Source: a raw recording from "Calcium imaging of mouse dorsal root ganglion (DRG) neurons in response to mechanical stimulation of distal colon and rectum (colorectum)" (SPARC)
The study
Mouse colorectum, spinal nerves and DRGs from T12 to S1 are kept connected ex vivo in warm Krebs solution. The colorectum is stimulated by distension, mucosal shear (20-30 ml/min) and then chemicals, to characterize colorectal afferents and locate them among ganglia.

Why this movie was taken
It is one recording of many, not selected for its content. It shows the L1 DRG of mouse 20191129 (male, 8.8 weeks, saline group). The file name indicates mucosal shear, meaning fluid flow along the colorectal lining; onset times are not recorded. VGLUT2 sensory neurons express GCaMP6f (brighter when calcium rises). Only a small share of a ganglion's neurons serve the colon. Top: widefield fluorescence, reduced in size. Bottom: same field, aligned, each spot's rise over baseline relative to its surroundings (black none, white 4%), lightly smoothed; it hides field-wide changes, and movement, focus shifts or debris can light it up. Rings or crescents there during shifts are probably dust. 175 frames, 0 to 34.8 s, one in 20 of 3500 kept, so brief events may be missed. Scale not recorded.

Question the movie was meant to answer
Do any neurons in this ganglion change calcium during mucosal shear, and if so, which and when?

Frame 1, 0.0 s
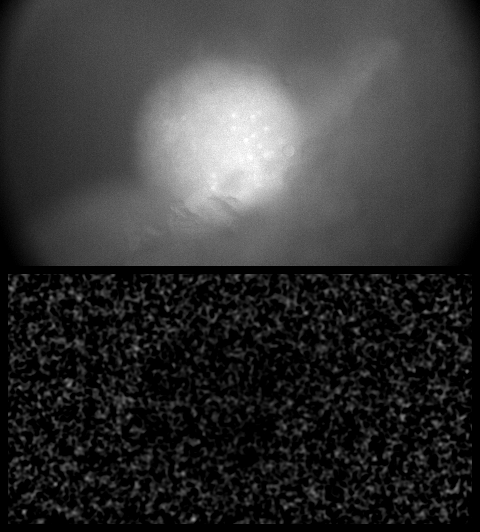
This L1 dorsal root ganglion houses the cell bodies of sensory neurons, including the few that probably send fibres through the lumbar splanchnic nerves to the colorectum. It forms the rounded, bright mass, and the paler bands leaving its opposite sides are probably its nerve and root. Each neuron has one axon that splits, with one branch to the periphery and the other to the spinal cord. Flow along the mucosa can deform sensory endings or, as known from other gut work, prompt enterochromaffin cells to release serotonin that excites them. The resulting spikes travel past the ganglion and can invade the soma, where voltage-gated channels admit calcium and GCaMP6f brightens. The experiment asks which somata, if any, receive such spikes during shear.

For now the ganglion appears to be at rest. VGLUT2 neurons give it a diffuse glow, much of it blurred from deeper cells, and the discrete bright points clustered on one side are probably somata with more indicator or higher resting calcium, so their brightness alone does not mean firing. The change map has only fine grain, no stronger over the ganglion than outside it, so no neuron stands above baseline. Whether flow has begun is unknown.

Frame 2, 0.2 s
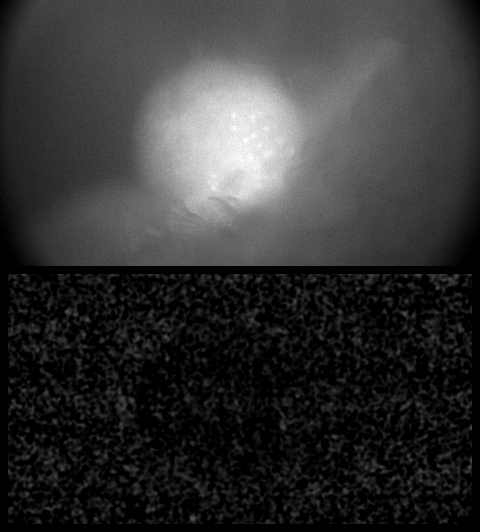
The ganglion's neurons stay quiet over these 0.2 s. The bright somata keep the same positions and relative brightness, and none rises as a cell-sized spot in the change map. The grain there is fainter than before, but it fades outside the ganglion as well as over it, so it reflects noise rather than falling calcium.

GCaMP6f is known to begin brightening within tens of milliseconds of a spike, so a strong burst invading a superficial soma could already have shown. The lack of one suggests that none of the well-focused cells fired strongly. It does not rule out one or two spikes, or activity in deeper cells, where glow from neighbouring neurons would dilute a small rise. Colonic afferents may simply not be driven yet, or this ganglion may hold few that respond to shear; a single quiet interval cannot separate these.

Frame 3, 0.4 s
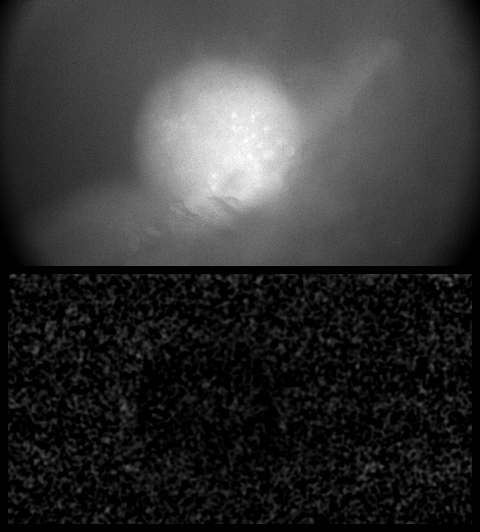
The ganglion's neurons remain quiet through 0.4 s, with no soma in the bright cluster showing a calcium rise in the change map. The only patch that lasts across both frames is a faint, diffuse one along the ganglion's margin, on the side away from the bright cluster. It has no rounded, cell-like outline and barely exceeds the surrounding grain, so slight movement of the bright tissue edge explains it better than a firing neuron.

The grain is weakest over the ganglion itself, as expected where abundant GCaMP6f gives more light and so less fractional noise. A strong response in a well-focused soma should therefore be easier to detect there, although blurred glow from other neurons would still dilute a weak or deep one. The continued quiet suggests little ongoing firing among the focused VGLUT2 neurons. It does not yet tell us whether they are insensitive to shear, because flow may not have started.

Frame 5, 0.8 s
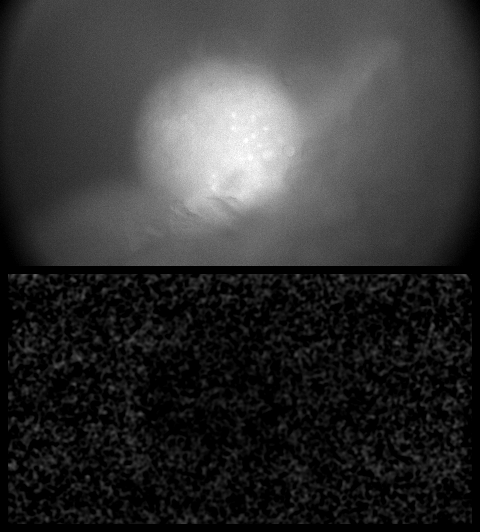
The ganglion's neurons still show no calcium response through 0.8 s: no soma, in the bright cluster or elsewhere, becomes a compact spot that persists in the change map. The faint patch along the margin lingers weakly at 0.6 s and has merged into the grain by 0.8 s. Its fading alone would not exclude a brief transient, since GCaMP6f signals can decay within a few hundred milliseconds, but its diffuse shape at the tissue edge still favours slight movement.

A few somata in the cluster look less crisp than at 0.4 s. That probably reflects a small focus change rather than falling calcium, and the map, which shows only rises, cannot settle it.

Many DRG neurons are known to be silent until their endings are stimulated, so this quiet fits a resting ganglion. If flow has already begun, it has not yet driven strong firing in the focused cells.

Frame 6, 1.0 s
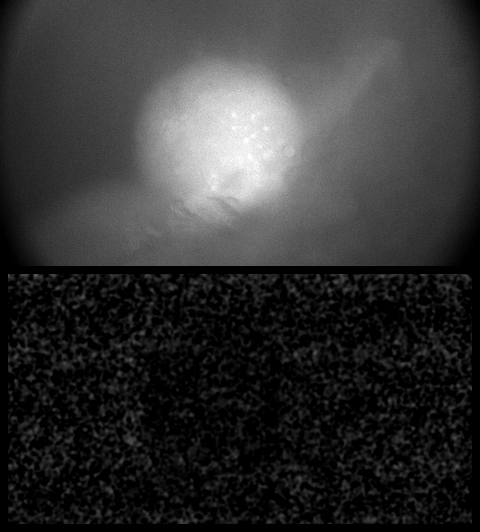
The ganglion's neurons remain quiet at 1.0 s, with no soma in the bright cluster rising above baseline. Several of those somata look crisper again, which supports the earlier reading that a small focus change, not falling calcium, had softened them. The only slightly stronger patch in the change map lies just off the ganglion's margin, on the side away from the cluster. It is barely above the grain, present in one frame, and sits where the tissue edge is steep, so noise or slight movement explains it better than a firing neuron.

A full second without a clear transient argues against sustained, strong firing in the well-focused VGLUT2 cells. GCaMP6f would sum closely spaced spikes into a lasting rise, and that should survive the gaps between the kept frames. Sparse single spikes could still go unseen, and whether flow has reached the colonic endings remains unknown.

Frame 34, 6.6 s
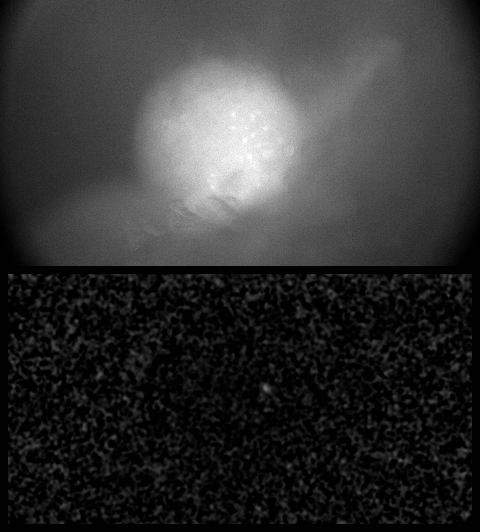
One neuron in the bright cluster has probably begun to fire, giving this ganglion its first convincing calcium rise. A compact, soma-sized spot is absent from the change map at 5.6 s, appears faintly at 5.8 s, is clear by 6.0 s and stays in place through 6.6 s. Spikes invading the soma would open calcium channels and brighten GCaMP6f in this way. The signal lasts at least 0.8 s, suggesting either a short train of spikes or the slow clearance of calcium after a brief burst.

The rise is only about 1–2%, but blurred glow from surrounding cells probably dilutes it. Movement is a poor explanation: the ganglion slid by a small fraction of a soma's width between 1.0 and about 3 s, then held still, and the cell brightened almost 3 s later while its bright neighbours did not. That earlier slide could mark the start of flow, but handling would look the same. The cell's isolation fits sparse colonic innervation, but spontaneous firing or input from another target is equally possible without a known flow onset.

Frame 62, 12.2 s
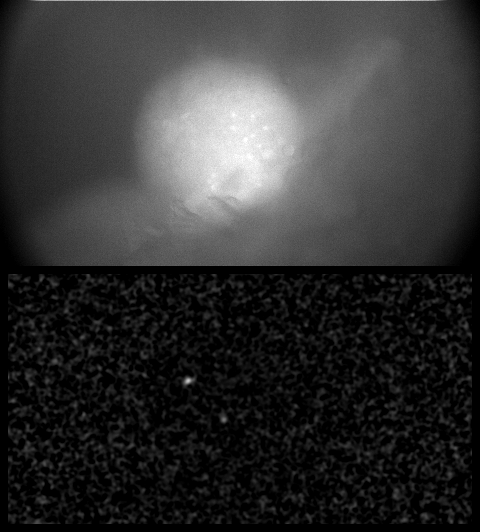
Two more neurons have raised their calcium since the first one cleared, so firing is appearing in scattered cells rather than spreading through the ganglion. The cluster neuron active at 6.6 s rose further, peaked near 7.2 s and was back near baseline by about 9.5 s. A soma on the side away from the cluster then rose sharply from 10.4 s to a peak at 11.0 s, the largest signal so far. It declined to 12.0 s and turned up again at 12.2 s. A fast rise followed by a slower fall fits a burst of spikes and then calcium clearance, with the upturn suggesting a fresh group of spikes.

The second soma, in the ganglion's middle, began to rise at 11.2 s, peaked at 11.8 s and was slightly weaker at 12.2 s. Tissue position and focus stayed steady throughout, and the bright cluster stayed dark in the map, so a shared shift does not explain these cells. Neither stood out at rest, so resting brightness did not predict activity. Staggered firing could reflect shear reaching separate colonic endings at different times, but spontaneous discharge or input from other targets remains possible.

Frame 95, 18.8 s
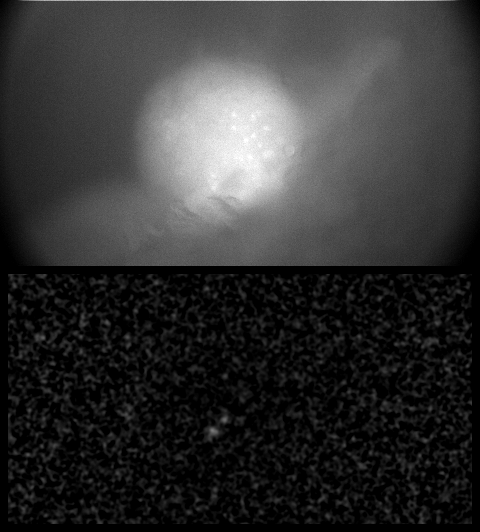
The neuron in the ganglion's middle has probably fired again, and a close neighbour has now joined it, so the same cell can be recruited repeatedly. Before this, the strong neuron on the side away from the cluster rose twice more, peaking at 12.4 and 13.6 s, then cleared to baseline by about 16.5 s. Three peaks on one raised level suggest repeated groups of spikes rather than one long decay. The middle neuron's first episode ended by about 14.4 s. Its calcium rises again from 17.8–18.0 s and holds through 18.8 s. Because calcium had cleared in between, this is a new discharge.

The neighbour is barely detectable at 18.6 s and clear by 18.8 s; its softer spot suggests a deeper soma. From about 16 s the ganglion also begins to rock slightly, roughly once a second, but both cells hold their signals rather than following the rocking.

Adjacent cells could share a stimulus. Coupling through satellite glia is less likely, because dye did not pass between cells in young adult mouse DRG [PMC9916822]. Repetition fits intermittent input. The rocking may reflect flow or tissue contraction, so it does not identify shear as the cause.

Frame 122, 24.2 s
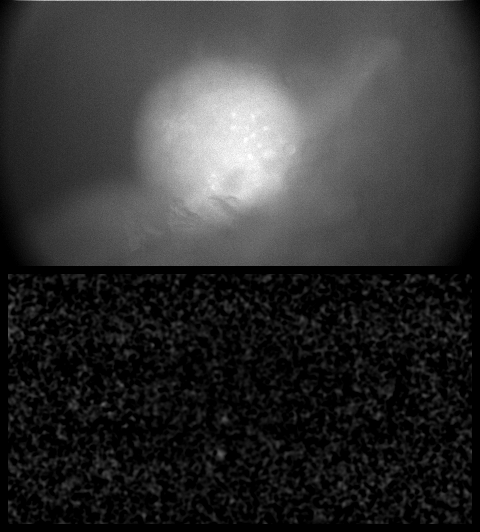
The neuron in the ganglion's middle has held its calcium up for about 6 s, while its neighbour fired more briefly and returned to baseline. The neighbour brightened further to a peak at 20.0 s, then fell to near baseline by about 21 s. The middle soma stayed raised without a gap from 18.0 s, with small peaks near 20.4 and 21.6 s, and faded from 23.2 s to 24.2 s. In earlier recordings of this kind, DRG GCaMP6f returned to baseline within 1–2 s of a spike [PMC6513768], so a plateau this long implies continued spiking. The two cells' different endings weaken the idea of tight coupling between them.

The ganglion's rocking, about once a second, has grown stronger. The spot near the surface fold, which shows at 23.2 s, dims at 23.4 s and returns by 24.0–24.2 s, follows that rhythm. So does the ring-like speck at the cluster's edge, lighting in opposite phase at 22.8 and 23.6 s. Both are better explained by movement than firing. The middle neuron does not flicker with them, so its plateau is probably real activity.

The middle neuron is so far the best candidate for intermittent input, though shear remains unproven as its source.

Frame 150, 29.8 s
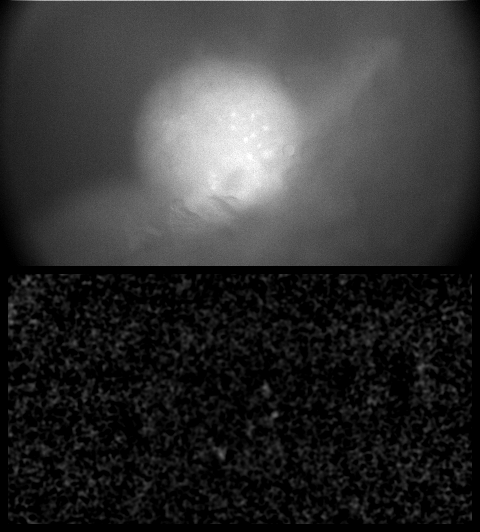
The cluster neuron that fired near 6 s has probably fired again, while the middle neuron cleared its calcium to baseline by about 25.5 s. The cluster soma's signal returns at the same place from about 27.4 s, peaks near 28.2 s and is still raised at 29.8 s. The ganglion had already rocked through several similar cycles without lighting this spot, so movement alone does not explain it. A second episode some 20 s after the first suggests a cell that discharges in bouts of several seconds.

A second spot beside the cluster's bright somata appears at 28.4 s, dips, is strongest at 29.4–29.6 s and is weaker at 29.8 s. It partly follows the rocking, so firing there is plausible rather than secure, although earlier cycles left it dark.

The ring-like object at the cluster's edge lights as a crescent on every cycle, as a speck on the optics would. The fold spot also keeps time with the movement. Activity stays sparse and uncoordinated, with no shared onset to suggest a response to shear.

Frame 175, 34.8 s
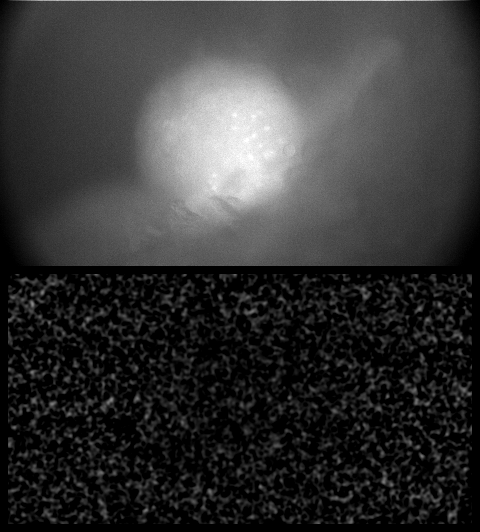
A neuron on the fold side of the bright cluster was probably firing briefly as the recording ended. Its compact spot emerges at about 32.4 s, peaks near 33.2 s and fades by 34.6 s, a rise and decay that fit a short burst. A broader patch beside it, which makes the signal look elongated, stays nearly level from 31 to 34.6 s. It borders a bright soma and had been creeping up for many seconds, so slow drift explains it better than firing. Both cluster spots from 29.8 s had cleared by about 31.5 s.

The rocking stopped abruptly at 31.2 s, when the ganglion shifted sideways. The brief burst came later, during slow drift, so it is less secure than earlier events. The stop might mark the end of flow, but nothing here reports flow directly.

Over the recording, a few neurons raised calcium one at a time or in small overlapping groups. The events near 6 s, 11–14 s and 18–24 s are the most convincing. The middle neuron and one cluster neuron each had two episodes. This sparseness fits the few colonic afferents expected here, but without a known flow onset it cannot separate shear responses from spontaneous firing or other input.

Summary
L1 sensory neurons send one axon branch to the periphery and one to the spinal cord. Peripheral spikes can invade the soma, where calcium entry brightens GCaMP6f. The VGLUT2 neurons were quiet until one cluster neuron raised its calcium from about 5.8 to 8.5 s, and again from 27.4 to 30.6 s. A neuron on the opposite side gave the largest signal, rising at 10.4 s, peaking at 11.0, 12.4 and 13.6 s, and clearing by about 16.5 s. A middle neuron was active at 11.2–13.4 s and continuously at 18.0–24.2 s; its neighbour joined at 18.8–20.4 s. Two other cluster cells rose less certainly, at 28.4–30.6 and 32.4–34.2 s. The ganglion rocked about once a second from 16 to 31 s, which explains the flickering ring and fold spots but not the sustained signals. Firing was sparse and staggered.

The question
Some neurons very probably change calcium during the recording: the cluster, opposite-side, middle and neighbouring neurons, at the times above. The two late cluster cells are less certain. Whether shear caused this is not answered. The rocking ends at 31 s here and in the other shear recording of this ganglion, and two distension recordings of it lack that rhythm, so it may mark flow. Both shear recordings also begin with a small slide at about 1 s. Flow could therefore have run from about 1 s or from 16 s; the first would include the early events, the second would not. No group of cells starts together at either time. A soma at the cluster neuron's place fires in bouts in all four recordings, under both stimuli and at varied times, so shear is a poor explanation for it. Brief transients between kept frames could be missed.

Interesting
First, the neighbour's place lights in both shear recordings and in neither distension recording, as a mucosal afferent's would. Such afferents are rare in mouse colonic splanchnic nerves, about 4% of mechanosensitive ones [PMC6288476]. The timing differs between recordings, so confidence is low. Repeated, timed shear, then lidocaine on the splanchnic nerve, would test it; retrograde tracing would show whether it serves the colon.

Second, a cluster soma that rose only weakly here, at 28–31 s, lies where a strong signal accompanies the two largest distension steps in a companion recording. It may be a colonic afferent tuned to distension, with flow perhaps stretching the wall slightly; this is a guess. Recording pressure during shear would test it.

Third, the active neurons were mostly no brighter at rest than their surroundings, while the bright somata stayed quiet. Resting brightness may reflect indicator level or cell type more than excitability. Few cells support this. Nerve stimulation followed by staining for GCaMP and subtype markers could compare bright and dim cells.

